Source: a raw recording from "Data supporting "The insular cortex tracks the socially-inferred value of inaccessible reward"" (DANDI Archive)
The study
Male mice learned that a cue predicts a chocolate milkshake. On separate days they got the cue with the milkshake out of reach while three, one or no other mice could get it; in another condition all could. Tests with innocuous and painful stimuli followed each session. The authors image the anterior insular cortex to ask how it represents a reward only others can reach, and whether exclusion changes responses to pain.

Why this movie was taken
It is one of many recordings across mice and conditions, not chosen for its content, and may be uneventful. It is a three-mouse exclusion session in awake male wild-type C57BL/6J mouse Cage20-M3 (highest social rank). A head-mounted one-photon miniscope views GCaMP7f (brighter when neurons are active) through a GRIN lens. Left: fluorescence. Right: dF/F against each pixel's 25th percentile in this clip, black -4.6% to white +41.5%. The clip covers 59.7 s from 32.0 min into a 54 min recording; 200 frames, about 0.3 s apart, each averaging 3 raw frames. Cue times and scale are unknown. The stored movie was motion-corrected and apparently spatially filtered: dF/F is relative, and dark halos may be artefacts. Bleaching is uncorrected.

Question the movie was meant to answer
Does activity in the imaged field change during this minute of the exclusion session, and if so where, when and how synchronously?

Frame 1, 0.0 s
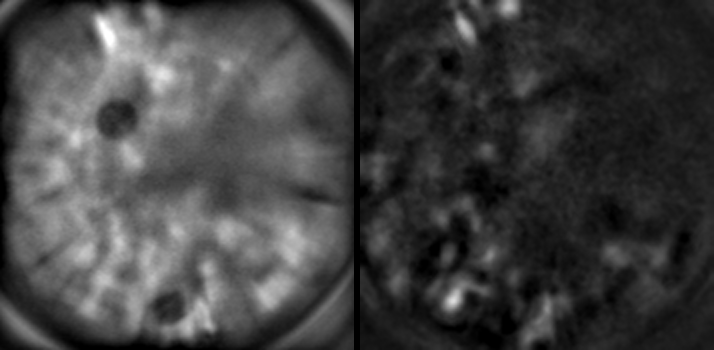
The anterior insular cortex of this awake mouse processes bodily, pain and social-emotional signals. Its strongest subcortical output in the mouse goes to the striatum, with thalamic and prefrontal links and a much smaller direct output to the amygdala (PMC7538160), so its firing can reach circuits for motivation. When a neuron fires, calcium enters through voltage-gated channels and binds GCaMP7f. The reporter itself is quick (half-rise about 0.13 s and half-decay about 0.28 s in fly neurons, PMC10060165), so slower changes reflect the firing, the cell's calcium or overlapping light. The session asks how this population behaves when milkshake is available to cage-mates but not to this mouse. With no cue times, activity here cannot be tied to the cue or to the sight of others drinking.

At the start the network is sparsely active. Three sources stand clearly and about equally above baseline: one near the lens margin, and an elongated source with a small neighbour at the opposite margin. Weaker patches surround the first, while a broad sector stays near baseline. Several patches are soma-like, but out-of-focus light from cells and neuropil blurs together in one-photon imaging, so each may hold more than one cell. The dark branching streaks in the fluorescence are probably blood vessels absorbing light. The quiet sector is also smooth in raw fluorescence, so it may hold few labelled or in-focus neurons rather than silent ones.

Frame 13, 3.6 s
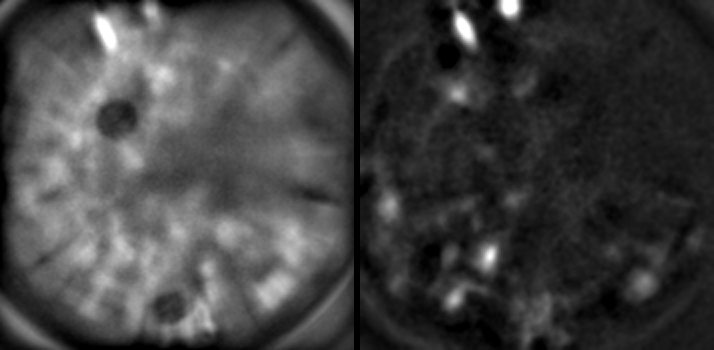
The imaged neurons are recruited one after another rather than as a single synchronous burst. The elongated source and its neighbour at the lens margin climb together from the start and are strongly bright by about 1.2 s, perhaps through shared input, though overlapping light could also link them. A patch deeper into the field switches on at 0.6-1.2 s, one on the opposite side builds from about 1.2 s, and a patch at the lateral margin and a compact soma-like source brighten mainly after 1.8 s. The vessel streaks stay in place, so tissue movement is an unlikely cause.

The marginal pair stays bright for over 2 s, longer than GCaMP7f usually takes to fade after a brief burst, so those cells are probably still firing; the display is at its ceiling here, so their true time course is hidden. The initially brightest patch persists but no longer dominates, and the diffuse signal near it fades slightly. The dark spot beside the elongated source was already below its baseline at 0.0 s and loses only about 2% of its raw brightness as that source climbs. It is therefore mainly a site that is inactive now but active for much of the clip from which its baseline was taken, with at most a small filter halo, and it need not mean inhibition. The smooth sector remains quiet.

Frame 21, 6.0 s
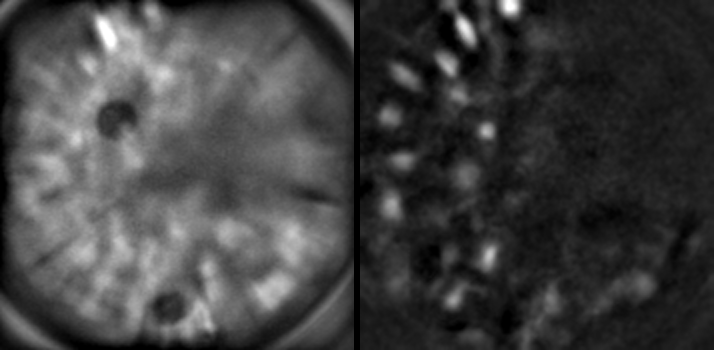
A group of neurons in one sector of the insular field now becomes active almost together, a more coordinated event than the staggered recruitment earlier. Until 4.5 s the population changes little. Several sources then rise faintly from about 4.8-5.1 s, including a compact soma-like one beside the round shadow deeper in the field, and two near the lens margin brighten only between 5.1 and 5.7 s. The lateral patch, which had dimmed, recovers with them. Onsets within about a second suggest shared input, possibly a sensory event or a change in arousal or movement, although coincidence of independent cells is not excluded. Tissue movement is less likely, since vessels and established sources stay put. Stretched shapes at the margin are probably GRIN aberration.

The marginal pair fades but stays bright, and the quiet sector does not join. The dark spot near the elongated source vanishes by 5.1 s, and one of the new sources appears there by 5.7 s. Raw fluorescence at that spot had been flat and now jumps by about half while the elongated source is still bright, so the darkness was the resting level of a cell that has just fired, not a filter halo.

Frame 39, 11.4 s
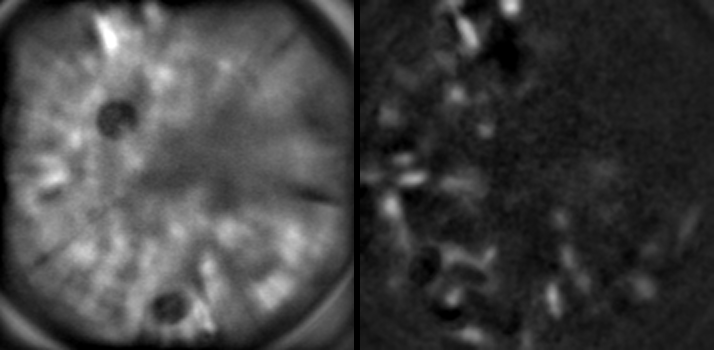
The coordinated group winds down cell by cell while neurons in other parts of the insular field take over, so activity turns over rather than stopping. Several of its members near the marginal pair dim gradually from 6.9 s and are faint by about 10.5 s. That is slow for GCaMP7f clearance alone, so their firing probably tapers off.

In a chain on the opposite side, one source rises at 6.9-7.8 s, a neighbour by 8.7 s and a faint extension by 10.5 s. Another cell beside the lateral patch appears at 8.7 s and strengthens until the end. These staggered onsets suggest sequential recruitment, not another shared burst. One source dims, then re-brightens at 11.4 s, consistent with renewed firing.

Two sources become bridged by signal from 9.6 s, perhaps from neuropil or an out-of-focus cell. A weak, diffuse patch at the quiet sector's edge suggests some labelled tissue there. A dark area deepens beside the marginal pair without those cells brightening, so reduced activity is possible, though a slight focus shift could contribute.

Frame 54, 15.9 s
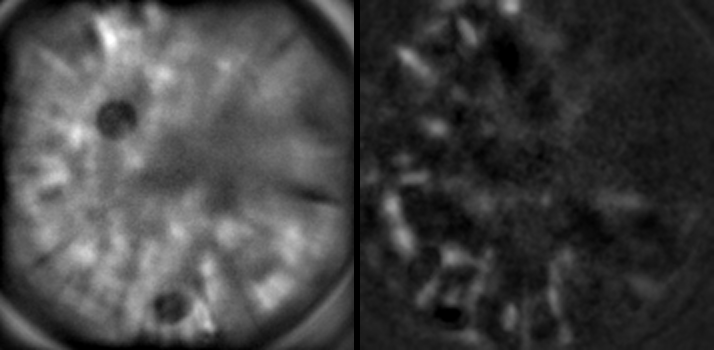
The insular population keeps turning over: long-active neurons taper off, and two previously quiet sources switch on separately. In the sector near the marginal pair, two compact, soma-like sources fade gradually from about 12 s and are nearly gone by 15.9 s. Between them and the lateral margin, a new source is first clear at 15.0 s and then strengthens. An elongated one closer to the lens margin appears only between 15.0 and 15.9 s and also brightens in raw fluorescence, which fits a rapid calcium rise from a spike burst. The elongated member of the marginal pair dims more than its neighbour, so shared input no longer explains both well.

A lateral source stays bright while the cell beside it rises at 15.0-15.9 s. Faint, diffuse signal spreads through the central field from 13.8-15.0 s, perhaps neuropil or blood-volume change. Thin bright and dark edges around the lower vessel-like spot probably reflect a slight tissue or focus shift, so they are weak evidence for new firing or inhibition. No field-wide burst occurs.

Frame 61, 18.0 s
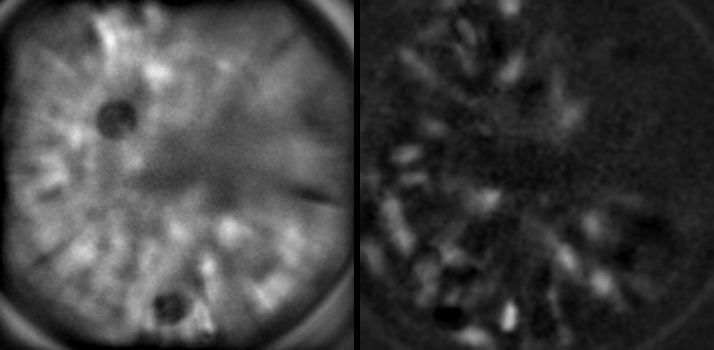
A new set of insular neurons is recruited over about two seconds, in a loose cluster rather than a synchronous burst. A broad central source and the first of two neighbouring soma-like sources, in the sector opposite the lateral patches, strengthen at 16.2-16.5 s. The second neighbour becomes distinct by 16.8-17.4 s, and a third source nearby emerges around 17.4 s. Near the lens margin, an already active cell climbs until about 17.4 s and then stays bright. Such gradual rises suggest accumulating spikes rather than one brief burst.

Far across the field, another source appears at 17.4-17.7 s and brightens in raw fluorescence too, and a lateral one strengthens at 17.7-18.0 s. Meanwhile an elongated source and a compact one elsewhere fade, so turnover continues. Common input could favour the early recruits, but the staggered onsets do not require it. Diffuse signal growing beside the quiet sector, whose interior remains flat, may be neuropil or out-of-focus cells. Large vessels stay put, arguing against gross movement, although a small focus shift could affect the faint strands.

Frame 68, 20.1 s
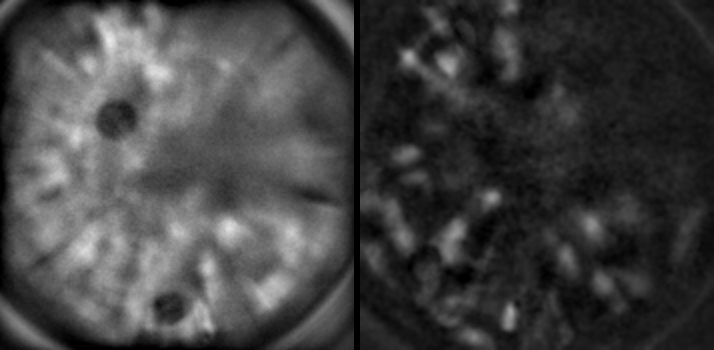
A local group of insular neurons now switches on within about a second, while members of the previous cluster fade, so turnover continues without a field-wide burst. Near one of the two round dark shadows, an elongated source that had also fired at about 15.5 s is bright again by 19.2 s, and faint signal extends inward along it by 19.5-19.8 s. A compact, soma-like cell beside it emerges at 19.8 s and is strong at 20.1 s, also in raw fluorescence, which fits a fresh spike burst. It occupies the same footprint as a source in the group event near 5.7 s, so individual cells are re-recruited within the turnover. A weaker source nearer the lens margin rises with it. These close onsets suggest shared local input; the strand could be a process, neuropil or another cell stretched by aberration.

Across the field, one neuron strengthens steadily from 18.6 s. In the earlier cluster, two sources dim as a neighbour brightens, and the broad central source weakens. The darkest spot, near the lens margin on the other round shadow's side, disappears by about 19.2 s although an adjacent source stays bright. Its raw fluorescence climbs by about a quarter by 20.1 s, so a source there has left its resting level; a focus shift or a lifting halo would not explain so large a rise. The quiet sector's interior remains flat.

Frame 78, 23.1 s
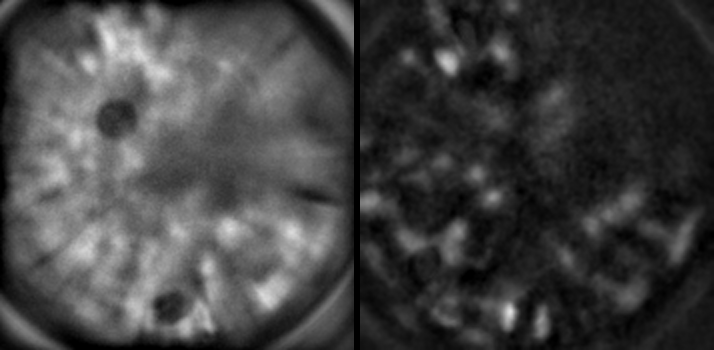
The local group near the round shadow separates in time, which weakens the case for sustained common drive, while new neurons join elsewhere. Its compact cell peaks around 20.7-21.0 s and then decays slowly, as after a strong burst with perhaps some continued firing. The source beside it fades along with its strand, but another neighbour nearer mid-field gains a brighter, more compact core. Much of the dark area beyond the latter two had been losing raw fluorescence steadily since about 6 s, with no step when they brightened, so it is mainly a long, slow dimming of that tissue; a filter halo adds little there.

Between the fading lateral pair and a persistent soma-like source, two compact cells appear together at about 21.6 s, one strengthening by 22.2 s. A diffuse glow precedes them, perhaps neuropil or out-of-focus cells. In the earlier loose cluster, older members dim as an adjoining chain and an elongated marginal source rise from about 21 s. Near the other shadow, the neuron already active there stays bright, and a neighbour joins at about 22.2 s and strengthens. Several regions thus recruit cells within 1-2 s, but without a field-wide burst.

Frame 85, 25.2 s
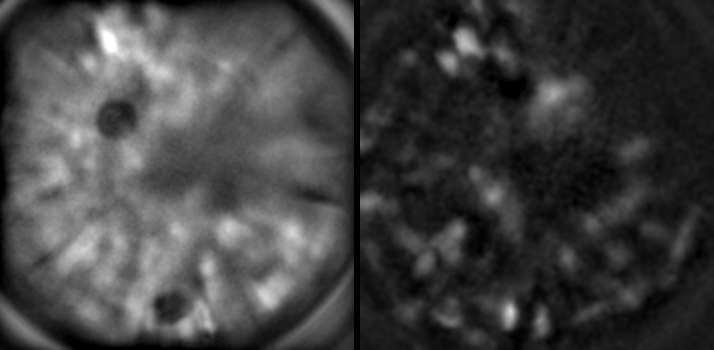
A new source now switches on near the lens margin as most recently active insular neurons quiet down, so turnover continues without a field-wide burst. In the group by the first round shadow, it appears at about 23.7 s and is strong by 24.6-25.2 s. It lies over the inner half of the elongated source that dominated the first seconds and had since faded to baseline, so either that cell fires again or a second cell overlaps it. It also brightens clearly in raw fluorescence, as expected from a spike burst. Its compact neighbour and the one nearer mid-field meanwhile dim over seconds, more slowly than the indicator alone would.

The diffuse signal beside the quiet sector brightens steadily and develops a core from 23.7 s. Its slow, broad rise suits neuropil or out-of-focus cells firing together, more than one focused soma. The dark spot beside it continues a decline that began well before this signal grew, so a filter halo explains little of it, and it need not mean inhibition.

A source at the quiet sector's far edge emerges around 23.7 s and another between older lateral sources by 24.6 s, while the adjoining chain and elongated marginal source fade. The persistent mid-field cell gains a faint tail from 24.9 s, perhaps a process or neuropil. The active pair near the other shadow stays bright, suggesting continued firing.

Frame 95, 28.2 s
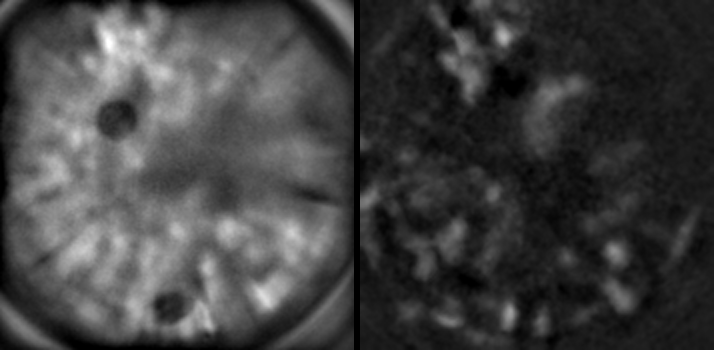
Two local groups of insular neurons now add members in sequence while older sources fade, so recruitment is local and staggered, with no field-wide burst. By the first round shadow, the recently activated marginal source dims as a neighbour deeper in the field rises from 25.8 s, is clear by 26.7 s, then extends inward. The extension could be neuropil, a process or a second cell. A compact source across the dark gap brightens mainly between 27.6 and 28.2 s, as expected from a fresh spike burst.

In the opposite sector, a soma-like source strengthens over 25.8-26.1 s, and a neighbour nearer the lens margin follows at 27.3-27.6 s. Local input could link them, but the lag argues against a single shared burst.

The diffuse signal beside the quiet sector loses its core and spreads into an arc, which fits shifting neuropil or out-of-focus activity better than one soma. The mid-field cell and its tail fade, and the pair near the other shadow weakens, suggesting reduced firing.

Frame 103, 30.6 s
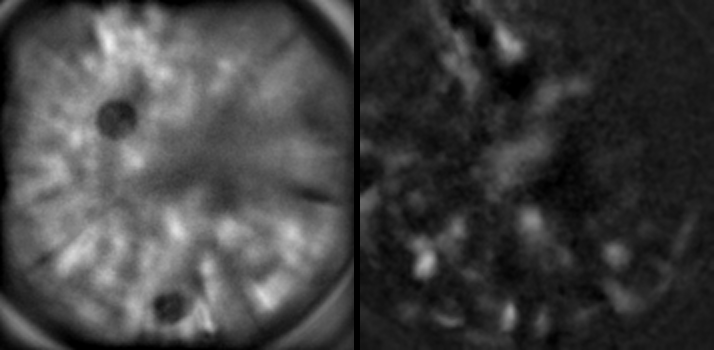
Activity now passes between neighbouring insular neurons while a diffuse signal spreads through mid-field, so turnover continues without a field-wide burst. In two adjoining soma-like sources away from both round shadows, the one nearer the lens margin strengthens, mostly after 29.7 s, as its deeper partner dims; their opposite trends argue against shared drive. Between this pair and the quiet sector, another soma-like source appears at 29.4 s and is bright by 30.3 s, also in raw fluorescence, as expected from fresh firing. The compact mid-field cell nearby has already faded.

The arc beside the quiet sector extends inward from about 29.1 s while its outer part weakens. This gradual displacement suggests neuropil or out-of-focus cells being recruited in turn, though a blood-volume change or slight focus shift could contribute.

By the first round shadow, the source across the dark gap grows brighter and broader as the opposite group fades. Its new peak sits beside the core that fired near 21 s rather than on it, so a second, overlapping cell probably joins. The gap itself stays at a steady low level while this happens, which argues against a filter halo as its cause.

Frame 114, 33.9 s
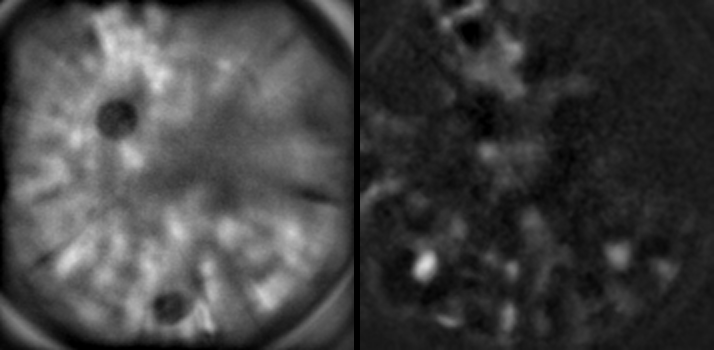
A broad patch of insular tissue by the first round shadow now becomes active, while single cells elsewhere switch on at different times. Between 31.8 and 32.4 s, diffuse signal fills much of the space between the compact source and the fading extension opposite, and it persists to 33.9 s. Its breadth suggests neuropil or out-of-focus cells. The compact source dims gradually. Nearer the lens margin, a dark hole opens from about 30.6 s over the elongated source that dominated the first seconds: its raw fluorescence falls by nearly a tenth to its lowest so far, so that cell is probably silent. Slight darkening at the shadow itself could be a filter halo or focus shift and is poor evidence of inhibition.

At the mid-field arc's inner end, a soma-like source emerges at 31.2 s and stays active as the arc weakens, so at least one focused cell contributes there. Between the round shadows' sectors, the earlier mid-field cell fades. Nearer the second shadow, a compact source appears by 31.8 s, peaks around 32.7-33.3 s and then dims over several seconds. A marginal strand gives way to a compact lateral source, while the brightest member of the adjoining pair keeps its signal high, probably through continued firing. No field-wide burst occurs.

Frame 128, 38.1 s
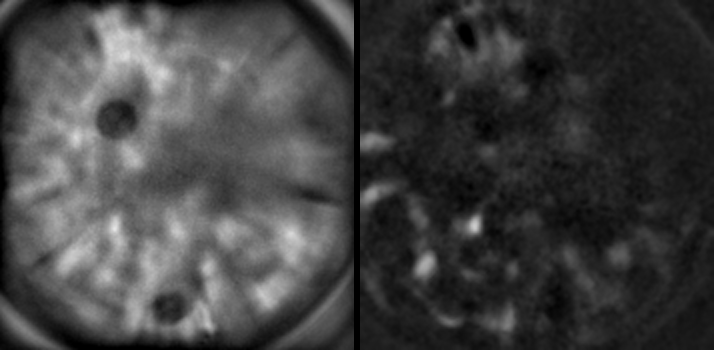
Insular neurons far apart now switch on one at a time over about four seconds, so recruitment stays staggered, with no field-wide burst. Near the first round shadow, a compact source appears between 33.9 and 34.5 s, then fades gradually over several seconds. GCaMP7f clears faster than that, so after a rapid onset the firing probably tapers, or the cell's calcium is itself slow to clear. An elongated source at the lens margin strengthens by 35.4 s and stays bright, suggesting continued firing. A mid-field source emerges around 36.6 s and is strong by 37.5 s, also in raw fluorescence, while a second marginal source appears only by 38.1 s.

The broad patch breaks up. One side brightens around 35.4-36.6 s as the rest dims, then signal rises on both sides of the neighbouring dark hole by 37.5 s and narrows it to an oval, consistent with several contributors rather than one uniform neuropil event. The oval that remains is the elongated source of the first seconds, still losing raw fluorescence and probably silent. A thin rim along the lens edge suggests a slight shift, so faint marginal strands are weak evidence. The mid-field arc and its focused cell fade, and the adjoining pair's brightest member weakens.

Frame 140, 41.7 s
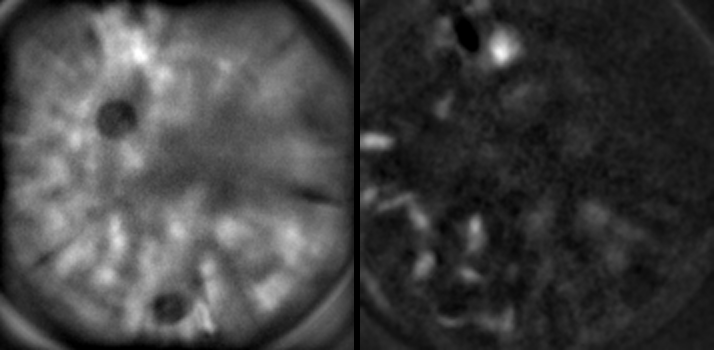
One neuron, or a tight cluster, now fires strongly near the far lens margin beside a persistently dark oval, while other insular sources switch on separately and there is still no field-wide burst. Diffuse signal there gives way to a compact core at about 39.9 s, which peaks near 41.1 s and then dims slightly. Its footprint matches the core that fired near 21 s, so this site is re-recruited. Raw fluorescence brightens too, and the rise over more than a second suggests accumulating spikes. The dark oval is the elongated source that dominated the first seconds. Its raw fluorescence has fallen by more than a third since then and is still falling, so it looks dark because it is now well below a baseline raised by its own earlier activity; this fits a silent cell and does not show inhibition.

Beside the round shadow deeper in the field, a wedge-shaped source jumps between 38.7 and 39.3 s, then fades over more than 2 s, slower than the indicator alone, so its firing probably tapers. The second marginal source strengthens by 39.3 s and stays bright, whereas its elongated neighbour fades. A bent strand joins that neighbour's inner partner at 40.5 s, perhaps a process or neuropil. The mid-field source dims, then extends toward the margin at 41.7 s, possibly through a second cell.

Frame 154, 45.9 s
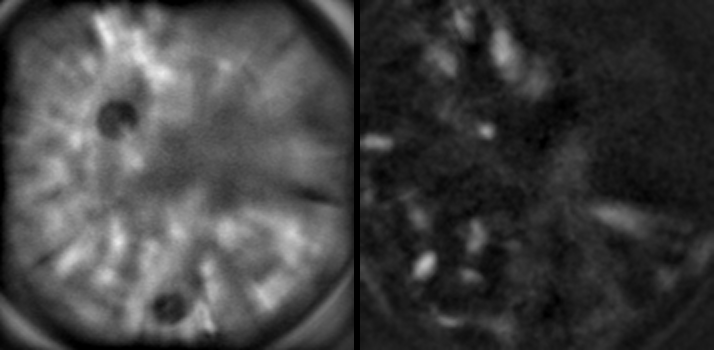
One insular neuron is recruited again, and the elongated source at the far lens margin, silent for many seconds, resumes firing. Beside the round shadow deeper in the field, a compact soma-like source appears by 42.3 s, peaks around 43.2 s and then decays over more than 2 s, slower than GCaMP7f alone, so its firing probably tapers. Its footprint matches the compact source in the group event near 5 s, which makes this its second event.

At the far margin, the strong source stays bright and a softer neighbour joins inward from about 43.2 s, probably a second cell or neuropil. The dark oval beside it shrinks by 45.3 s and is replaced by signal at 45.9 s, as raw fluorescence rises there and a nearby source, also seen at 5.7 and 20 s, appears. The oval is the elongated source that dominated the first seconds, and the returning signal has the same position, so renewed firing of that cell or cluster explains it far better than a lifting filter halo or a focus shift.

Elsewhere, a compact cell near the fading bent strand strengthens by 43.2 s and stays active. At the quiet sector's edge, an elongated source strengthens only after 44.4 s, with faint diffuse mid-field signal. Onsets remain staggered.

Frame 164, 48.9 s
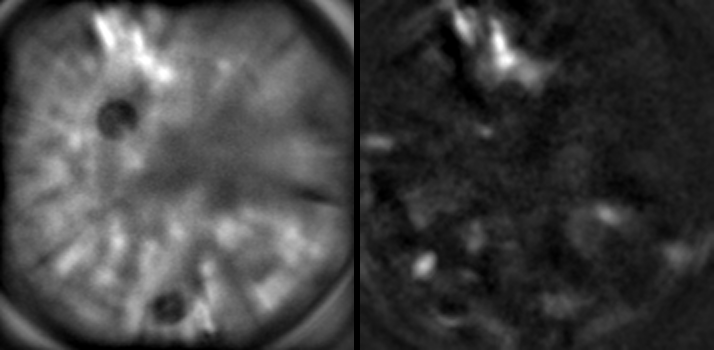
The neurons at the far lens margin now fire more strongly as a local cluster, while cells elsewhere mostly wind down. The reactivated elongated source strengthens first, by 46.8-47.4 s, supporting resumed firing there. The strong source and its inward neighbour climb mainly from 47.4 to 48.9 s, and raw fluorescence brightens with both sites. This gradual build-up over more than a second suggests accumulating spikes, perhaps with shared local input, though overlapping light could inflate the neighbour's rise. A source on the cluster's other side fades instead, so any shared drive is selective.

A dark band deepens beside the cluster from about 47.4 s. At its darkest it loses nearly a fifth of its raw brightness, more than the faint dips usually left around active sources in this recording, and it lies on the steep outer edge of the elongated source. Fading of the neighbouring source and a slight tissue or focus shift therefore explain it better than a filter halo alone; dark edges also change near the other shadow between 48.3 and 48.9 s.

The compact cell beside the deeper round shadow keeps fading. At the quiet sector's edge, the elongated source gains a compact core from 46.5 s as diffuse mid-field signal recedes. A lateral source and a diffuse patch become distinct only by 48.9 s. No field-wide burst occurs.

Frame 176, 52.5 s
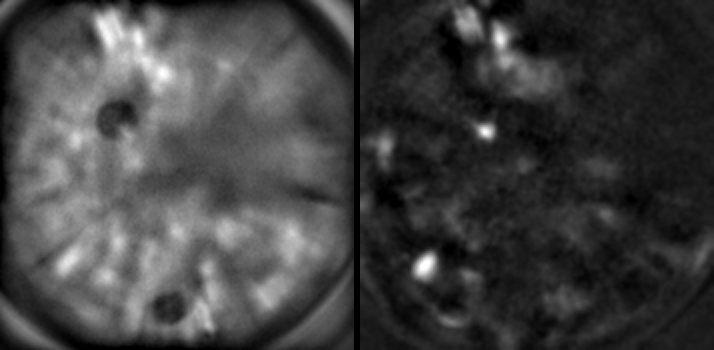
One insular neuron beside the deeper round shadow fires a new burst. The signal left from its earlier event had faded to about a third of its peak by 51.3 s, but a compact, soma-like core returns at 51.9 s and is strong by 52.5 s, with raw fluorescence brightening at the shadow's edge. The footprint is the same as at 5 and 43 s, so this is its third event in the clip and the site is recruited repeatedly at irregular intervals, though two closely overlapping cells remain possible.

The far-margin cluster loses its common trend. Its strong source dims at the inner core from about 50 s, while the end nearer the margin becomes brightest by 51.9-52.5 s and the inward neighbour broadens and weakens. Separate contributors are now likelier than one sustained drive, although a slight focus shift could redistribute light.

A compact source across the field dips, then strengthens from 51.3 s, consistent with renewed firing. The lateral source that emerged at 48.9 s fades after about 50 s, as does the source at the quiet sector's edge. There is no field-wide burst.

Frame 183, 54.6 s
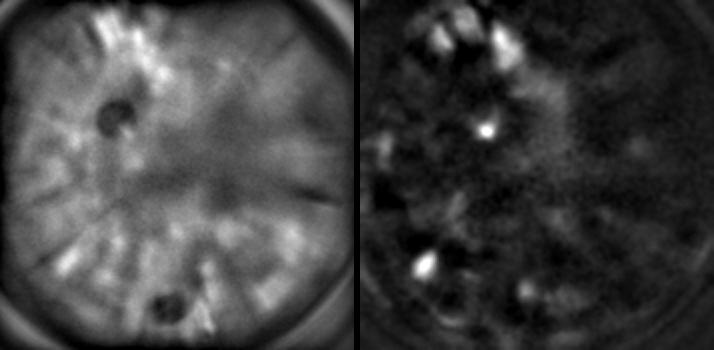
Recruitment quickens: activity at the far lens margin widens to another insular cell or tight cluster, several cells elsewhere switch on, and diffuse signal moves deeper into the field. The new marginal source is faint at 53.4 s and strong by 54.0 s, in tissue that was dark beside the reactivated elongated source. A fresh spike burst explains this well, though a slight shift may contribute, as lens-edge rims also change. The strong source re-brightens and broadens by 54.6 s, but its growing peak sits where an overlapping source fired near 30 s, not on the core of 41 s. At least two cells therefore probably contribute, and any shared input is selective.

From 54.0 s, the broad patch inward of it stretches into an arc along the quiet sector's edge. This again suits neuropil or out-of-focus cells recruited in turn, although blood volume could contribute.

The cell beside the deeper shadow stays bright, probably still firing; its faint strand may be a process or shadow-edge effect. A compact source by the other shadow emerges at 53.4-54.0 s, and one at the quiet sector's far edge returns faintly from about 53.7 s. The quiet sector's interior stays near baseline, so there is no field-wide burst.

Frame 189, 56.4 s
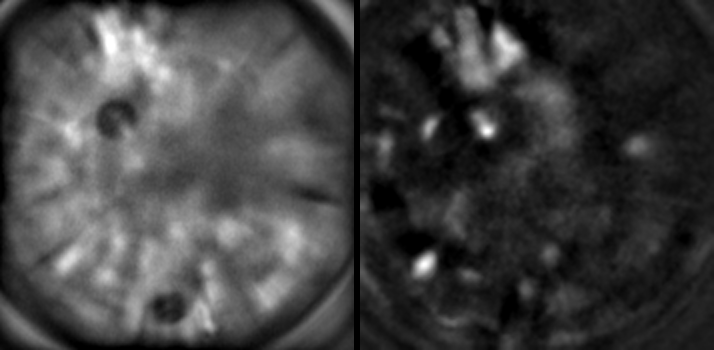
Insular activity spreads inward from the far-margin cluster while single cells switch on around it. Between the elongated source and the deeper round shadow, a broad source is first faint at 55.2 s, then climbs steadily to 56.4 s. Raw fluorescence brightens there too, fitting accumulating spikes in several cells or neuropil. A separate source at the inner end of the elongated one climbs with it and bridges the two, while the elongated source itself keeps dimming. The source that joined the cluster at 54.0 s dims meanwhile, and the strong source weakens slightly after 55.5 s, so drive is again selective. Dark bands deepen around the growing signal; filter halos may contribute, but fading neighbours and a sub-pixel tissue shift at this time probably do too.

Across the deeper shadow, a compact neuron emerges at 54.9-55.2 s and is bright by 55.8 s. The cell on the shadow's other side stays active and gains a lobe from 55.5 s, perhaps a second cell or process.

Far across the quiet sector, a source also seen near 24 s takes a second step upward at 55.5-56.1 s, marking some labelled, active cells there. The arc peaks near 55.5-55.8 s, then weakens slightly. Near the other shadow, one source fades as a neighbour appears at 56.1-56.4 s. Onsets remain staggered.

